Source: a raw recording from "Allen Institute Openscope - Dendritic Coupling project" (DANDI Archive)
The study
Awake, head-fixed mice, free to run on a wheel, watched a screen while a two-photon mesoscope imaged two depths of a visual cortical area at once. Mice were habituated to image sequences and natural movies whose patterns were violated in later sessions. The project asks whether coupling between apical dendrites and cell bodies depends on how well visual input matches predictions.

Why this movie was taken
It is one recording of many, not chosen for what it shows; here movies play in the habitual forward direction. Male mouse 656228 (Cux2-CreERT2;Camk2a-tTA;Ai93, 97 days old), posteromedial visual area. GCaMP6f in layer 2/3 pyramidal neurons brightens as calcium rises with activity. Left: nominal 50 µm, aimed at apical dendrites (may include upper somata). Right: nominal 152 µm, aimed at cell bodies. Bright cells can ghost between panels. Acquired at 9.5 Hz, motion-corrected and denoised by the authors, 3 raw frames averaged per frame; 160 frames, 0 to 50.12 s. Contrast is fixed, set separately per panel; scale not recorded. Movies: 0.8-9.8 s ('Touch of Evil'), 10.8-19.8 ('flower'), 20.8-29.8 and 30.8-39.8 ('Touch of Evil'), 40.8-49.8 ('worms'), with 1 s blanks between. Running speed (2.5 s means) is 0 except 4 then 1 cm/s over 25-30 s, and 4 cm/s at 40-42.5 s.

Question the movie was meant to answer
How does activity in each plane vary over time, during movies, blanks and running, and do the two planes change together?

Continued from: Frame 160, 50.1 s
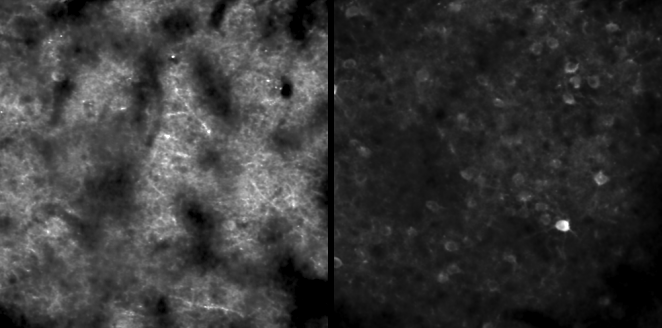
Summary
Layer 2/3 pyramidal neurons combine input near the soma with feedback reaching their apical tufts, and spikes or dendritic events admit the calcium that GCaMP6f reports. Here small, changing sets of neurons and dendrites took turns, and several sets recurred. The upper-cluster soma fired at 6.0, 13.9, 16.4, 34.4 and 35.9 s; one close neighbour fired separately at 37.8 s.

One superficial arbor at the left margin lit as a unit at 18.0, 28.4 and 45.4 s, dark within a second each time, and partly at 40.0 s. Two dendrites at the upper margins flared together at 28.1 and 48.2 s. Around 27.1-28.4 s, the brightest neuron, several dendrites and a probable upper soma brightened in close succession; a second joint event came at 34.4 s. Late in the recording, deeper neurons fired in turn near 42, 46.7, 47.3 and 49.5 s. Spikes probably drove the somatic rises; dendritic signals could also be local. Quiet cells may still have fired: under typical population imaging, indicator mice including this genotype reveal only a minority of single spikes [PMC8060029].

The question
The movie answers this partly. Activity varies cell by cell in both planes. The felt and deeper neuropil drift up and down together by several per cent. The one large shared change is a felt dip of roughly a tenth or more at 20.2 s, just into the blank after "flower", with a smaller deeper dip. Other blanks brought little, nor did blanks after "flower" in a primary visual cortex recording from this mouse, so it is not a regular offset response. Running gives no consistent effect: felt rose and a burst followed at 25-28 s, but running at 40-42.5 s brought mainly one strong deeper soma.

The planes sometimes change together (6.0, 28.1-28.7, 34.4 and 35.6-35.9 s), but often separately: the arbor at 18.0 s, the soma at 19.5 s and the upper dendrites at 48.2 s had no clear partner. No dendrite was traced to a soma, and ghosts mimic partners, so within-cell coupling is unresolved.

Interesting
1. Four superficial spots lit with the upper-cluster soma about 5 s into the first and third "Touch of Evil" showings, but not the second, when running began around that time. Film content gated by state could explain it. The recurrence is fairly certain, the cause is not: the soma also fired 5.6 s into "flower". The angular soma is a warning, firing about 8.7 s into three clips but not the other two. Many repeats with shuffled order, sorted by running, would test both.

2. The margin arbor usually fired whole, but at 40.0 s only its lower branch and body clearly lit. Fewer spikes or local branch input could do this. Confidence is moderate, from one weak event. Faster imaging of soma and branches together would decide.

3. The brightest neuron's dendrites flooded with the long superficial dendrite at 28.1-28.4 s, yet its soma took about five seconds to settle. The dendrite could be its tuft or share its drive; slow decay could reflect indicator buffering or continued firing. The timing is fairly certain, the identity is not. A structural z-stack, unsaturated imaging and targeted patch recording would separate these.

